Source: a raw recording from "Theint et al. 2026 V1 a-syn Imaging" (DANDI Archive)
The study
Lewy body dementias involve alpha-synuclein aggregates in cortical neurons and impaired visual perception. The authors inject primary visual cortex (V1) of Thy1-jRGECO1a mice with alpha-synuclein pre-formed fibrils, which seed aggregates, or a control solution, and image the awake mice through a cranial window over the following months.

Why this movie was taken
It is one of many recordings of spontaneous or visually evoked activity, not chosen for what it shows. Awake head-fixed mouse, upper layers of V1, 6 months after injection; the file does not say which injection. Two-photon imaging of jRGECO1a, a red calcium indicator that brightens in neurons and their processes when they fire; it does not report aggregates. Left: fluorescence. Right: same field, dF/F against each pixel's 30th percentile, black 0% to white +60%; faint flickering grain is photon noise. By protocol, gratings in one of 8 directions were shown to the opposite eye for 1 s, with 3 s gray between; onsets and directions are not in the file. Excerpt of 59.6 s, 150 frames, 0.4 s each (4 raw frames averaged), 1.1 µm per pixel. Frames rigidly aligned; motion in depth and bleaching uncorrected; picture may be rotated or mirrored.

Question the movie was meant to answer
Which neurons change their calcium signal while gratings are shown, when, and how strongly; across the collection, does cortical alpha-synuclein pathology affect this activity?

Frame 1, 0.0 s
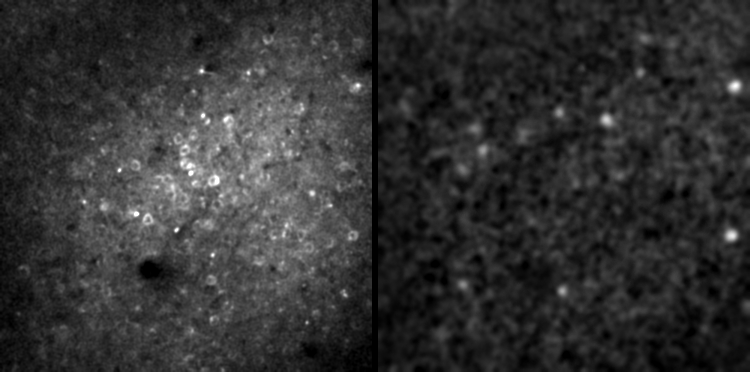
The neurons here are mostly excitatory pyramidal cells of upper V1, which Thy1 typically drives. Their somata appear as rings because jRGECO1a fills the cytoplasm and largely spares the nucleus, while the haze between them is neuropil, the mesh of dendrites and axons. The large dark gap is probably a blood vessel, which carries no indicator. When a cell spikes, calcium enters through voltage-gated channels and jRGECO1a brightens, then fades over hundreds of milliseconds as calcium is cleared, so each 0.4 s frame blurs individual spikes.

In healthy mouse V1, many of these cells prefer particular grating directions, so each grating should recruit only a subset. The recording asks which cells respond and how strongly; across animals, it asks whether synuclein pathology changes this. This mouse's injection is unknown, and aggregates are invisible here.

At this moment the network is sparsely active. Three somata, two near one edge of the field and one in its upper part, stand well above their baselines, with several weaker ones, while the neuropil shows no broad rise. Some of the brightest resting cells, including those in the central cluster, show little dF/F, so their brightness probably reflects indicator level or resting calcium rather than current firing. Whether a grating is on cannot be told.

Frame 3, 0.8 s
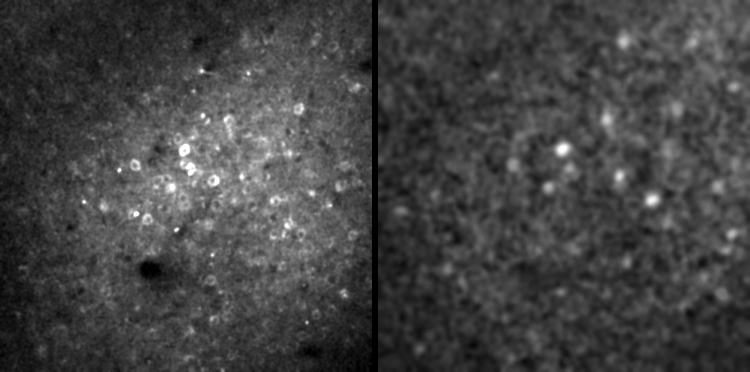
Activity passes from one small set of neurons to another, while the local network becomes more active overall. Of the cells active at the start, one edge cell stays strong at 0.4 s and then nearly halves by 0.8 s, which fits calcium being cleared after a burst. The other edge cell dims only slightly, so it probably keeps firing. The upper-field cell falls at 0.4 s and is back at its starting level by 0.8 s; clearance cannot do that, so it has probably fired again.

By 0.8 s a different set has brightened sharply, led by one soma in the central cluster and another to the side of it, with several weaker ones. That central cell was near baseline before, so its cluster is not silent.

The neuropil begins to rise at 0.4 s, before most of these somata, and is higher across the field at 0.8 s. The blood vessel and the compact inert spots do not brighten with it, so this is probably calcium in many axons and dendrites carrying increased synaptic traffic. A grating onset could cause this, but so could a change in arousal.

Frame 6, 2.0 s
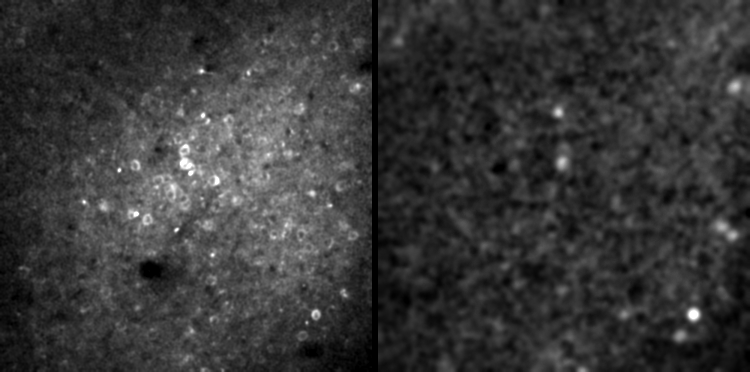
The raised activity that began near 0.4 s subsides, and firing moves to other neurons. The central-cluster soma holds a plateau from 0.8 to 1.6 s and has about halved by 2.0 s. That suggests repeated firing for about a second, since one brief burst should already be fading. The soma to its side peaks at 1.2 s and is almost back to its starting level by 2.0 s, as expected when calcium clearance outpaces entry.

Other cells join at different times: two near one edge at 1.2 s, one flanking the cluster mainly at 1.6 s, and one near a corner from 1.6 s, strongest at 2.0 s. A soma touching the first central cell rises from 1.6 s and stays up as that cell fades, so even adjacent neurons are not locked together.

The neuropil falls back through 1.6 and 2.0 s, probably because synaptic traffic wanes. Several somata dim abruptly together at 2.0 s, which clearance alone can explain: in Thy1-jRGECO1a mice the signal halves within roughly 110 to 180 ms of a grating response (PMC6181368). A roughly one-second episode would suit a grating, but one episode cannot separate this from spontaneous activity.

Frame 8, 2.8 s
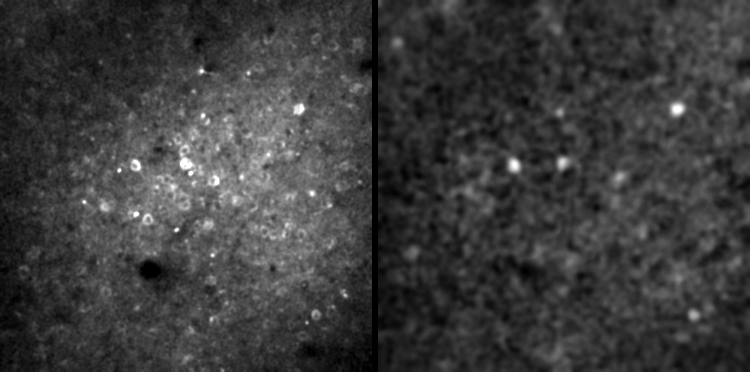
Firing moves to another handful of neurons while the wider network holds a moderate level. Two well-separated somata begin brightening together at 2.4 s and are strong by 2.8 s: one toward the upper edge, and the cell flanking the central cluster that was bright at 1.6 s and had faded by 2.0 s. The flanking cell is therefore firing a second time. Their shared timing could reflect common input, visual or internal, but one coincidence cannot show that they are connected or similarly tuned.

The central soma that took over at 2.0 s remains elevated, so it is probably still firing. The upper-field cell holds through 2.4 s, then fades by 2.8 s, as calcium clearance would predict once firing slows.

The corner cell loses more than half its signal by 2.4 s and the pair near the edge also dims. Clearance at this indicator's speed is enough for that, and the corner cell has edged up again by 2.8 s, so it has probably not stopped firing. Without a large neuropil rise, this looks more like sparse, perhaps spontaneous firing than a second network-wide episode.

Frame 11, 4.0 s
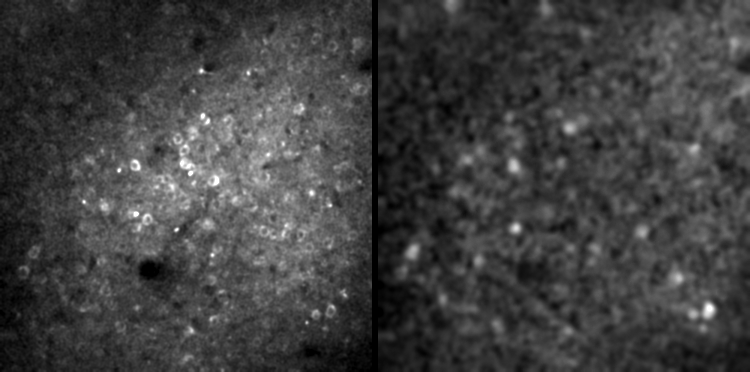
Firing passes to new neurons, at least one cell from the last set fires again, and the wider network becomes active once more. The soma beside the central cluster dims at 3.2 s, rebounds at 3.6 s and stays raised at 4.0 s. Calcium clearance alone cannot reverse a decline, so this probably marks another burst. Its partner toward the upper edge rebounds less at 3.6 s and falls away by 4.0 s, so the two share some timing without being locked. The second central soma changes little and is only slightly lower by 4.0 s.

Near a corner, the cell that fired at 2.0 s builds again to 3.6 s and drops at 4.0 s, just as its immediate neighbour becomes bright. This is another case of adjacent cells firing at different times. New somata also appear near the opposite edge and below the cluster at 4.0 s.

The neuropil rises at 3.6 s to about the level it reached at 0.8 s and is still high at 4.0 s. If the 0.4 s rise marked a grating onset, the next would be due near 4.4 s, so this second broad rise would start in the gray period. It is probably ongoing, internally generated activity.

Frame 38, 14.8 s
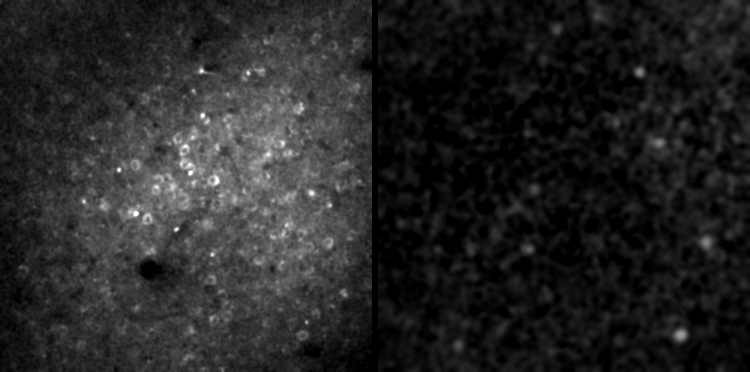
Shared activity returns on a regular beat, and by 14.8 s the circuit is back to sparse, weak firing. The soma to the side of the central cluster, active at 0.8 s, brightens again at 4.8, 8.8 and 12.8 s and falls to near baseline between. The neuropil, still high at 4.8 s, peaks at 8.8 and 12.8 s. A 4 s interval is the protocol's grating cycle, so this cell probably answers each grating. At 12.8 s many other somata, including some in the cluster, join it; all ebb through 13.2 and 13.6 s.

Other cells follow their own schedules. A soma toward the upper edge is intense from 4.8 to 5.6 s and again from 7.2 to 8.0 s. An upper-field soma climbs from 10.0 s to about 140% above baseline, dips at 11.2 s, recovers by 11.6 s and fades after 12.0 s. It must be firing repeatedly, and the 12.8 s episode did not start it. A cell near the edge is strongest at 13.2 to 13.6 s and outlasts the neuropil rise.

Neuropil is lower at 14.8 s than at 4.0 s. Inert bright spots have not dimmed, so quieter processes are likelier than bleaching or a focus change.

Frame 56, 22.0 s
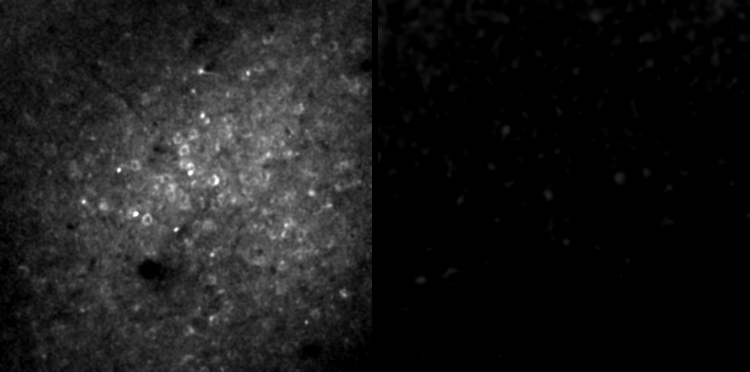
The neurons pass through two more beats of the 4 s rhythm, with network activity falling almost to nothing between them and again by the end. The neuropil rises sharply at 16.4 s, sinks below baseline by 18.4 s, is high from 19.2 to 20.4 s and has collapsed again by 22.0 s. The compact inert spots hold their brightness throughout and the pattern of cell bodies at 22.0 s matches that at 14.8 s, so tissue moving in depth does not explain these swings. They are probably real changes in synaptic traffic. Cells with little activity simply sink toward the surrounding haze.

The soma to the side of the central cluster keeps time, brightening at 16.8 and 20.8 s. An upper-edge soma is bright with it from 16.8 s and a cell farther to the side on both beats, so each grating probably recruits its own subset.

The rise near 19.2 s begins before the next beat is due and is not led by these cells. Another soma strengthens from 19.6 to 20.4 s, probably firing repeatedly, and drops by 20.8 s. Arousal or movement could raise the whole network in this way, but neither is recorded.

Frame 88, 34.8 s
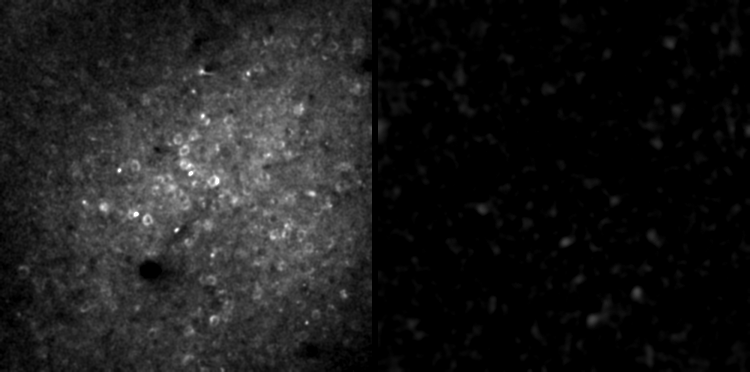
The network answers three more beats of the 4 s rhythm, each with a shared rise in signal and a few selected neurons. The neuropil peaks at 24.8, 28.8 and 32.4 s, and the soma to the side of the central cluster brightens at 24.8, 28.8 and 32.8 s. Eight or more consecutive transients at the protocol's interval make a grating response the best explanation.

Its companions change from beat to beat. Many somata join at 24.8 s; at 28.8 to 29.2 s a cell farther to the side dominates. At 32.8 s the strong ones are the side soma, one in the central cluster and one in the upper field, which outlast the neuropil and fade through 33.6 s as calcium is cleared. The same three were among the strongest at 0.8 s, eight gratings earlier. With 8 directions in the protocol, the same direction may have returned, and these cells may share a preference for it.

Another cell, near the side soma, is bright at 34.4 s, between beats, and mostly dim by 34.8 s, so sparse firing continues independently. The neuropil also rises briefly at 31.6 s, before the beat, so not every shared rise is visually driven.

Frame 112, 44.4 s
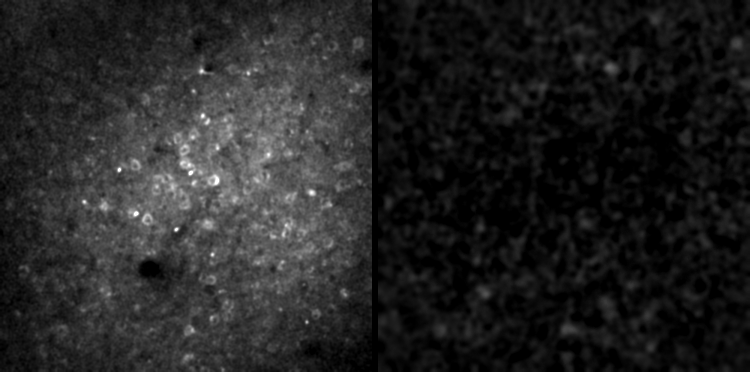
Two beats of the 4 s rhythm recruit the expected cells, and then several other neurons fire together off the beat. The neuropil rises at 36.8 and 40.8 s with the soma to the side of the central cluster, while a lower-corner soma is much the stronger from 36.8 to 37.6 s. These are probably grating responses.

At 42.8 s two somata near one edge, one below the central cluster and one in the upper field brighten sharply, one of the edge pair to about twice its baseline, some with little dF/F at 42.4 s. By 43.2 s the edge pair is fading but still raised, as expected during calcium clearance. The soma below the cluster was bright at 40.4 s, is mostly lost by 43.2 s and returns at 44.0 s, so it probably fires in repeated bursts. Shared excitation probably recruited this group, but it comes about 2.4 s after the preceding response began and leaves out the beat-following soma, so spontaneous activity or arousal fits better.

At 42.0 s the neuropil is about 10% below baseline, then jumps and falls again by 43.2 s. Inert spots keep their brightness through this, so it is probably a brief network lull followed by a shared burst.

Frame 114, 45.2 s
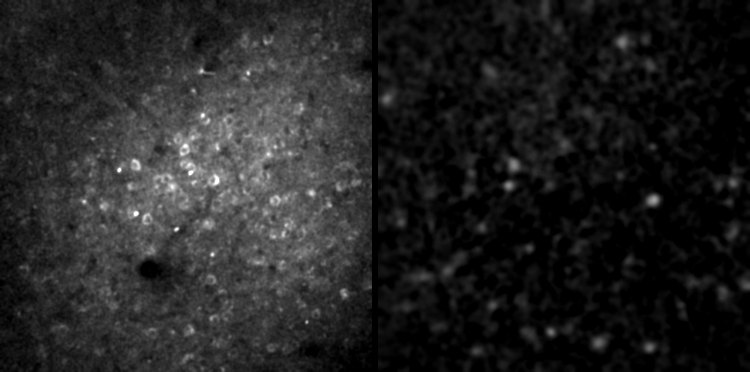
The neurons respond together on the next beat of the 4 s rhythm, probably to a grating, and several hold their signal after the field-wide rise is gone. At 44.8 s the beat-following soma to the side of the central cluster stands out again, with a close pair on the cluster's other flank and an upper-field cell that was also strong at 32.8 s. By 45.2 s the side soma and the pair are dimmer but still raised, which fits gradual calcium clearance or firing that continues while the grating lasts, while other somata brighten near the lower edge.

The neuropil jumps from about 5 to 16% above baseline and is nearly back 0.4 s later. That is within this indicator's reach, since its signal halves in roughly 110 to 180 ms in Thy1 lines (PMC6181368), and many processes releasing and clearing calcium together would produce it. In other mouse V1 recordings, neuropil follows gratings more reliably than single somata do (PMC5519560).

A lower-field ring that appears at 44.8 s and largely fades by 45.2 s fits the same brief recruitment. The side soma was at baseline at 44.4 s, so it rises within one frame.

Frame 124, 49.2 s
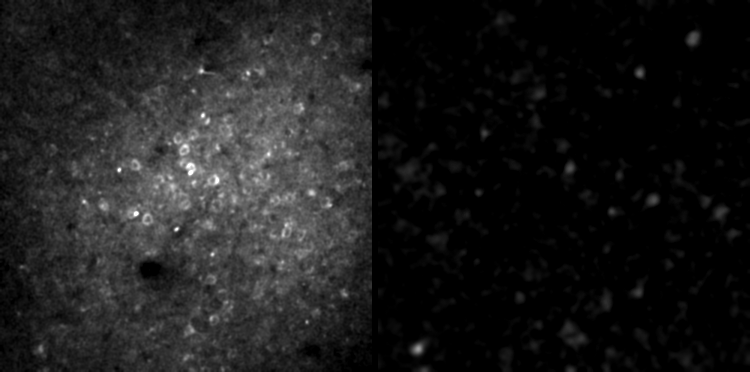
The neurons drop out of the previous episode and, after a quiet stretch, a different, sparse group begins to fire. By 46.0 s the neuropil and nearly all somata read below baseline, the deepest lull so far. One upper-field soma, only weakly raised at 45.2 s, is by then intensely bright, so this is probably a strong burst of its own in a quiet network. It has nearly disappeared by 46.4 s, which a single brief burst and fast calcium clearance can account for.

Two somata are faintly raised at 48.4 s and somewhat stronger by 49.2 s: one in the central cluster, and the beat-following soma beside it, bright at 45.2 s and now responding weakly. The neuropil rises briefly at 48.8 s. A lower-corner soma becomes the strongest, and another appears near the upper edge. This starts on the 4 s beat, so a grating probably drove it.

The corner and upper-edge cells were also active together near 16.8 s, eight gratings earlier, as would be expected if the same direction had returned. The response is smaller than at 44.8 s and recruits few cells, perhaps because this direction suits few of them, or because the network is in a quieter state.

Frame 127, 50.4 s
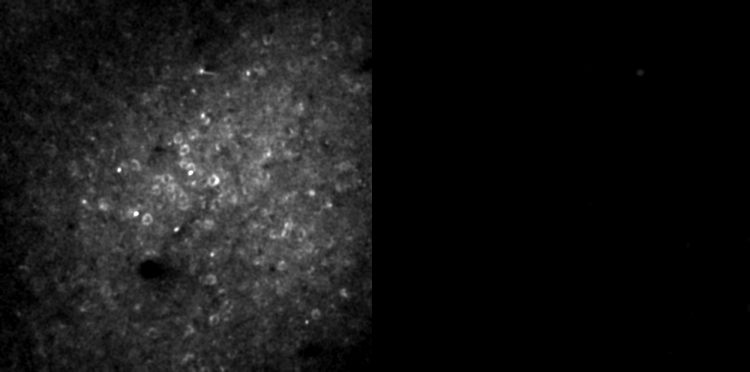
The sparse response that began near 48.4 s ends in a brief shared rise at 49.6 s, and the network then falls into a short lull. The lower-corner soma, already active at 49.2 s, reaches about 90% above baseline as the neuropil rises, while a soma to the side of the central cluster, near baseline before, becomes strongly bright. The upper-edge cell weakens against this general rise as another cell some distance along that edge brightens, so individual neurons are being recruited and released. If a 1 s grating began near 48.4 s, these late cells fire around its end, so they could be answering its later part, its disappearance, or something internal.

By 50.0 s nearly all these signals are lost, and by 50.4 s almost every cell reads at or below baseline. Signals that halve in under 0.2 s can fall this far in 0.4 s once firing stops. Inert bright spots and the central rings stay as they were, so the neurons have probably quietened together rather than left the focal plane. The black dF/F view means below the usual level, since values under baseline are not shown; it does not mean that every cell is silent.

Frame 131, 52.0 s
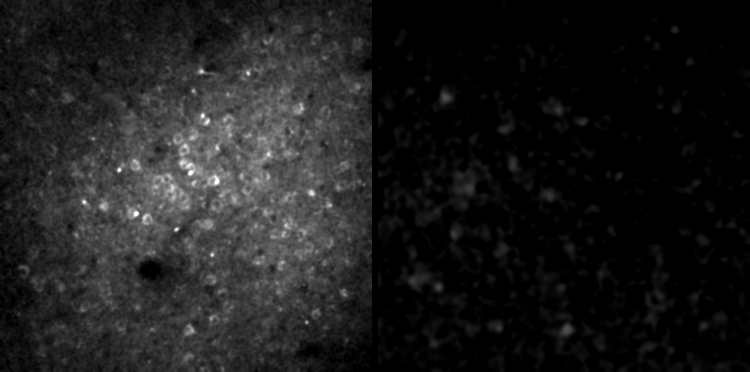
The neurons resume firing within 0.4 s, so the lull at 50.4 s was brief. With inert spots unchanged across it, the recovery looks like renewed activity and not a return to focus. At 50.8 s a soma near the lower corner is strongest, joined by two neighbours farther up that side and a soma across the field. The corner cell stays bright at 51.2 s and is lost by 51.6 s, while one of the neighbours fades sooner than the other. The cell across the field weakens, disappears, then brightens again at 52.0 s, probably from a second burst.

The neuropil rises first in the quarter of the field around the corner cell, to about 6% above baseline, and holds there to 51.6 s, when the other side of the lower field also rises; by 52.0 s little remains anywhere. Travelling cortical waves usually cross so small an area within tens of milliseconds, so this is probably one local population becoming active before another. The cause of that regional start is not visible here.

The start is 1.6 s before the next 4 s beat is due, so this is probably spontaneous activity.

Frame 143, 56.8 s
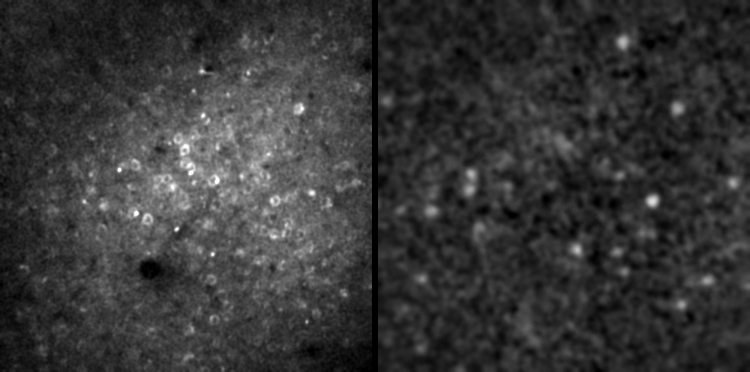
For about four seconds the neurons fire sparsely, a few at a time, and then many of them stand out together within 0.8 s. The beat-following soma to the side of the cluster is weakly raised from 52.8 to 53.6 s and lost by 54.4 s. With a cell farther to the side, it forms a small response on the expected beat, although the neuropil does not rise. The same two led at 20.8 s, eight gratings earlier. Other somata come and go off the beat: one beside the central cluster at 54.4 s, then a cluster cell and two distant cells at 56.0 s. One of the latter, below the cluster, peaks at 56.4 s as the neuropil begins to rise.

At 56.8 s about a dozen somata, including an adjacent pair, rise above a neuropil increase across the field, and the beat-following soma is the strongest. This is again on the 4 s beat, so a grating probably drove it. The cluster cell active at 56.0 s no longer stands out, so recruitment is selective. Two gratings in a row thus met very different responses, perhaps because their directions differ or because network excitability does; the recording does not separate these.

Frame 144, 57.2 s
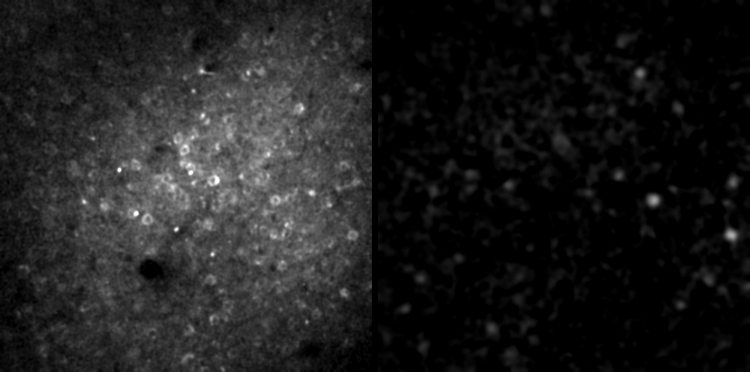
Most of the neurons recruited at 56.8 s lose their signal within one frame, while one keeps its signal and a few others rise. The neuropil falls from about 13% above baseline to baseline across the field, and the soma below the central cluster vanishes almost completely. Falls of this size in 0.4 s are what calcium clearance should leave after a brief burst, because jRGECO1a in Thy1 lines halves in roughly 110 to 180 ms (PMC6181368). The adjacent pair dims together but stays faintly raised, as decay after a slightly later or larger burst would leave it.

The beat-following soma to the side of the cluster remains bright against this general loss. It is probably still firing while the grating lasts.

Near the edge on that same side, another soma becomes bright. This cell was already active at 0.0 s and in the response near 13.2 s, again later than the rest, so it has probably fired late rather than come into focus. A weaker cell toward the upper edge also appears. The brief neuropil rise and the selective somata together look like one short, probably visually driven volley.

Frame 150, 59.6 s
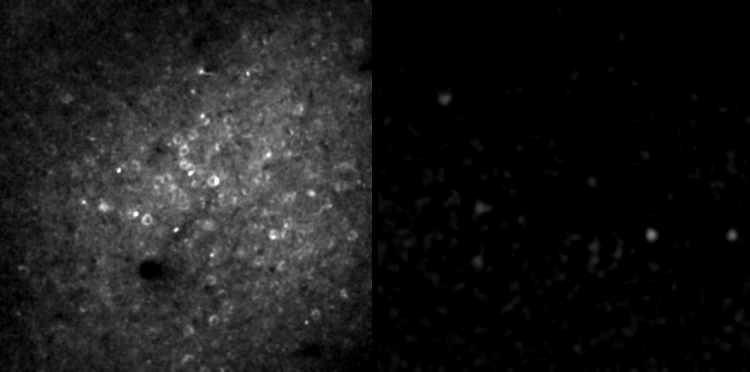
The network ends the recording in sparse firing, with a few neurons producing clean calcium transients. The clearest is an isolated soma in the upper field: faint at 58.4 s, intense at 58.8 s, then dimmer at 59.2 s and faint by 59.6 s. A fast rise with slower clearance is what a burst of spikes should leave. The neuropil falls to or below baseline at 58.8 s, so general brightening cannot explain it.

Below and to one side of the central cluster, one soma stays raised from 58.4 to 59.2 s, and its neighbour peaks at 59.2 s as it begins to dim. A third cell farther below appears mainly at 58.8 s.

The edge soma from 57.2 s stayed bright at 57.6 s, faded, and is raised again at 59.6 s, which makes repeated firing likelier than one passage through focus.

This cluster of transients falls about 2.4 s after the guessed grating onset, so it is probably spontaneous. Without stimulus times, neither tuning nor any pathology effect can be judged here.

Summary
V1 pyramidal neurons take up calcium when they spike, which brightens jRGECO1a, and they dim as it is cleared. Two kinds of activity are interleaved here. One keeps a 4.0 s beat: the neuropil rises, usually peaking near 0.8, 8.8, 12.8, 16.4, 20.4, 24.8 s and so on to 56.8 s, in 13 of 15 cycles, and a changing subset of somata joins it. One soma beside the central cluster responds on all 15 beats, from about 0.4 s into each cycle until just before 2 s. The other kind is sparse, off-beat firing: central cells handing over activity up to 2.0 s, a soma firing for about 3 s from 10.0 s, a shared burst at 42.8 s, and transients at 58.4 to 59.6 s.

I had blamed many of the swings, including the lull at 50.4 s, on depth or brightness changes. Compact inert spots stayed within a few percent while neuropil swung by 20% or more, and the tissue pattern was stable, so most swings were probably real activity. The slow neuropil decline, which those spots do not share, probably reflects a quieter network more than bleaching.

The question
Largely, for which cells respond and when. Grating-driven activity is well supported: 43 of 261 active sites are locked to the beat. A dark-screen recording from the same mouse shows no such rhythm, whereas three other mice viewing gratings show it in the whole-field signal. Light leaking from the display is an unlikely cause, since it would brighten dim edges as much as bright tissue, and it did not. The locked cells' response pattern also returns after eight gratings (mean correlation 0.32, none of 5,000 shuffles as high) and not in the gray periods. This fits eight directions shown in a repeating order and cells that prefer some of them. Which direction each cell prefers cannot be read without the log. Responses ranged from under 20% to beyond the +60% scale. One mouse with an unknown injection, and no aggregate marker, says nothing about any pathology effect.

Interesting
First, cells active together on one grating were active together again 32 s later: the cluster, side and upper-field somata at 0.8 and 32.8 s, the corner and upper-edge somata near 16.8 and 48.8 s. The recurrence is fairly certain. Shared direction preference is the likely reason, but only two passes were seen. The stimulus log, or a longer stretch of this recording, would test it.

Second, the soma that responded to every grating probably has broad tuning, or follows contrast or onset, while neighbours were selective. Touching neurons also fired at different times (central pair, 1.2 to 2.0 s; corner pair, 3.6 to 4.0 s). Mouse V1 mixes preferences among neighbours with only weak clustering (PMC4974656), so this is expected in kind. Tuning curves would show whether the broad cell is exceptional.

Third, several compact, filled bright spots stayed constant while the neuropil around them rose and fell. Non-responsive jRGECO1a in lysosomes is known from mouse V1 (PMC4846379) and from Thy1 lines (PMC6181368), but lipofuscin or unhealthy cells could look alike. Their inertness is clear, their identity a guess. Emission spectra and histology for lysosomal markers, with phosphorylated synuclein, would distinguish them.

